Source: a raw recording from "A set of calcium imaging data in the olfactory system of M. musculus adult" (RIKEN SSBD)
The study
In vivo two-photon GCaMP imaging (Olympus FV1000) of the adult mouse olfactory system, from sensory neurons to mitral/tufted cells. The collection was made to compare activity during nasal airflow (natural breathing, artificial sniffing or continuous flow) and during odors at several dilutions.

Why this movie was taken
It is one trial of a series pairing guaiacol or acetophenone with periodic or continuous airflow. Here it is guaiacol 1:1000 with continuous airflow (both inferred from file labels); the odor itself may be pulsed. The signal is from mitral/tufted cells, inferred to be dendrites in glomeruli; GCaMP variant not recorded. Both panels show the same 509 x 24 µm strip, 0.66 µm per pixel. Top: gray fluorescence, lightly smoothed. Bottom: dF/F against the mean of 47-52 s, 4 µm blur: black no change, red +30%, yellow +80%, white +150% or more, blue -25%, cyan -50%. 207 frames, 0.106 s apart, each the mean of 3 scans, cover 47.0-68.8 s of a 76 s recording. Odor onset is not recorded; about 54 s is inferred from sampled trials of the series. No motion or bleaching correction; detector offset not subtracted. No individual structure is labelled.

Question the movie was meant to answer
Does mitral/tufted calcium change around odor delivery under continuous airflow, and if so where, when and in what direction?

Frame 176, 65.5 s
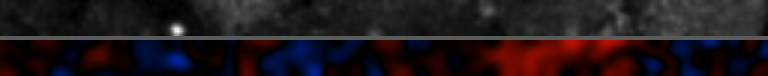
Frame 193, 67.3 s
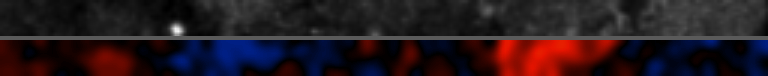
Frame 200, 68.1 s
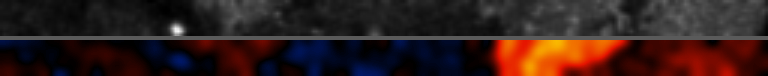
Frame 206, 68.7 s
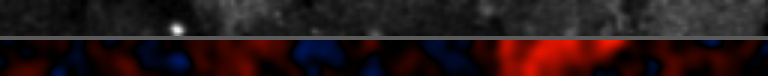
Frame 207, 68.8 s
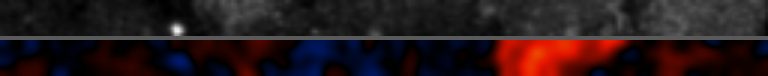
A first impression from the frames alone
The after-response grows again late, with rebounds that become larger and closer together. Seen: after a low near 65.5-65.6 s, the tufts rise at about 66.3, 67.3-67.4 and 68.1 s, and again slightly at 68.5 s. The largest, locally +50-70% at 68.1 s, comes nearly 8 s after the last odor pulse. From the rise at 65.0 s the intervals shorten, roughly 1.3, 1.1, 0.7 and 0.4 s. The notes call this irregular, but a tail that re-grows is not a simple decay of lingering odor or of calcium. The notes report that a repeat guaiacol trial also climbs at its end. Inference: a delayed second phase, for example intrinsic bursting of tufted cells, release from slow inhibition, or odor returning from mucus or by retronasal flow. A handful of events could look accelerating by chance.

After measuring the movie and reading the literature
Smell after-response fades, then slowly climbs again
In one territory (probably a glomerulus) of a mouse olfactory bulb, the calcium signal left after a guaiacol stimulus falls for about five seconds and then rises again in both trials (2 of 2), but the claimed quickening of its bursts does not hold up.

What cannot be tested comes first. No airflow-only trial, respiration, odor concentration or receptor-terminal signal is available, and the recording after 68.8 s was not shown. The test of odor specificity came out mixed, and the test of acceleration came out against the claim.

What is seen: mitral and tufted dendrites in one neighbour territory respond to guaiacol early and very strongly, relax when the odor ends, reach a minimum near 65.5 s and then climb until the file ends. This happens in 2 of 2 guaiacol trials, by 0.36 and 0.25 of baseline; the largest equivalent change before odor in six movies is 0.096. When every trace may choose its own best window, this territory gains 0.37 and 0.28; the other 28 territory-by-movie traces reach at most 0.21. The gain survives removal of the 68.05 s spike (+0.25). The adjacent main responder stays at baseline. The rise belongs to one territory in one field, so it cannot be extended to glomeruli in general.

Against a clean odor effect: N also rises slightly in both acetophenone trials with continuous airflow (+0.07, +0.09) and not in the two with periodic airflow (-0.02, -0.05). Airflow mode may therefore contribute; guaiacol also drove N about twice as strongly, so odor, drive and airflow are confounded. High correlation of the two smoothed guaiacol traces (0.93) proves nothing, because unrelated pairs reach 0.94 to 0.99.

The acceleration rests on four intervals found at one peak threshold. Other thresholds and other regions of the same territory add or remove events, sizes are not monotonic, and the repeat has no trend. Event maps differ among themselves.

Could processing have made it? Three-scan averaging cannot create a rise lasting 3 s. The late position is stable to 0.1 pixel, the bright landmark shows no common change, and there is no late saturation in N or repeated frame. The strip sees a slice of the territory, and the excerpt ends while the signal is still raised, so its peak and end are unknown. A slow oscillation cut short is possible.

My preferred reading is recovery of a strongly driven glomerulus from transient suppression or adaptation, with irregular bursts on top, at slightly under even odds. That mechanism is untested. Changing odor input at the epithelium is the chief rival.

The nearest paper opened, PMC13066794, reports odor information for 10-15 s after odor in the same dendrites, with an inverted pattern. A positive, re-growing tail in an ON territory is what remains, from two trials. The source paper was not found or read.

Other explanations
1. Returning, retronasal or metabolised odorant, or slow clearance under continuous flow (0.3). For: larger with guaiacol, and seen only with continuous airflow. Against: the main responsive territory falls to baseline (-0.01 at 66-69 s), so N would need to be more sensitive; it may be, as it responds first (frame 74). Not separated from the best explanation.
2. Effect of the air stream itself or its unrecorded switching (0.12): rise in 4 of 4 continuous and 0 of 2 periodic trials, but 2 to 5 times larger with guaiacol. Locking to the 0.60 s cycle is weak: coherence 0.30 and 0.13.
3. Slow spontaneous fluctuation coinciding twice (0.1). Against: pre-odor best-window rise in N is at most 0.10 in six movies. For: only two trials; spontaneous transients occur in N before odor (trials 9 and 10).
4. Drift, focus, bleaching, display (under 0.05). The bright spot changes from 0.905 to 0.926 of baseline in main and 1.059 to 1.052 in the repeat, so no common focus change.
5. True accelerating bursting of tufted cells (under 0.05).

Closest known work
PMC13066794 (opened, passages), the nearest: mouse M/T glomerular dendrites imaged by two-photon keep odor information for 10-15 s after single odors, with suppression of ON glomeruli and rebound excitation after suppression during odor. Same: cell type, compartment, post-odor seconds. Differs: there OFF is anticorrelated with ON; here a strongly ON territory stays above baseline, dips and climbs. Left as new: only that shape, in one territory and two trials; not found in the passages read. It cites Patterson et al. 2013, odor afterimage (not in the search results, not opened).
PMC3578271 (opened, passages): juxtaglomerular OFF and inhibited responses locked to offset; other cell type, no late regrowth in passages read.
PMC13684750 (opened, passages, a check, preprint): nasal metabolites delay glomerular input by 50-200 ms; supports a peripheral rival in principle, but far shorter than seconds.
PMC8275716 (opened, search terms gave no match): uninformative.
PMC7244196 (abstract only): infra-slow M/T oscillation, in the accessory bulb.

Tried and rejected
Acceleration of bursts (fails across thresholds, ROIs and repeat). The 0.93 correlation of smoothed traces between the guaiacol trials as evidence of repetition: other pairs reach as much (N, repeat against acetophenone trial 10: 0.94; A, several pairs up to 0.99), so it is dropped. One fixed tuft as the source of all events: maps correlate with the 68.05 s map at 0.70, 0.52, -0.08, 0.53. Locking to the 0.6 s cycle. Motion, focus, repeated frames, saturation. Carry-over baseline: F0 in N is 0.064 and 0.065 in guaiacol, 0.063-0.084 elsewhere. Exponential-plus-offset fit to 61.5-65.5 s leaves +0.27 and +0.36 after 67.5 s, though the fit to the fast fall is crude.

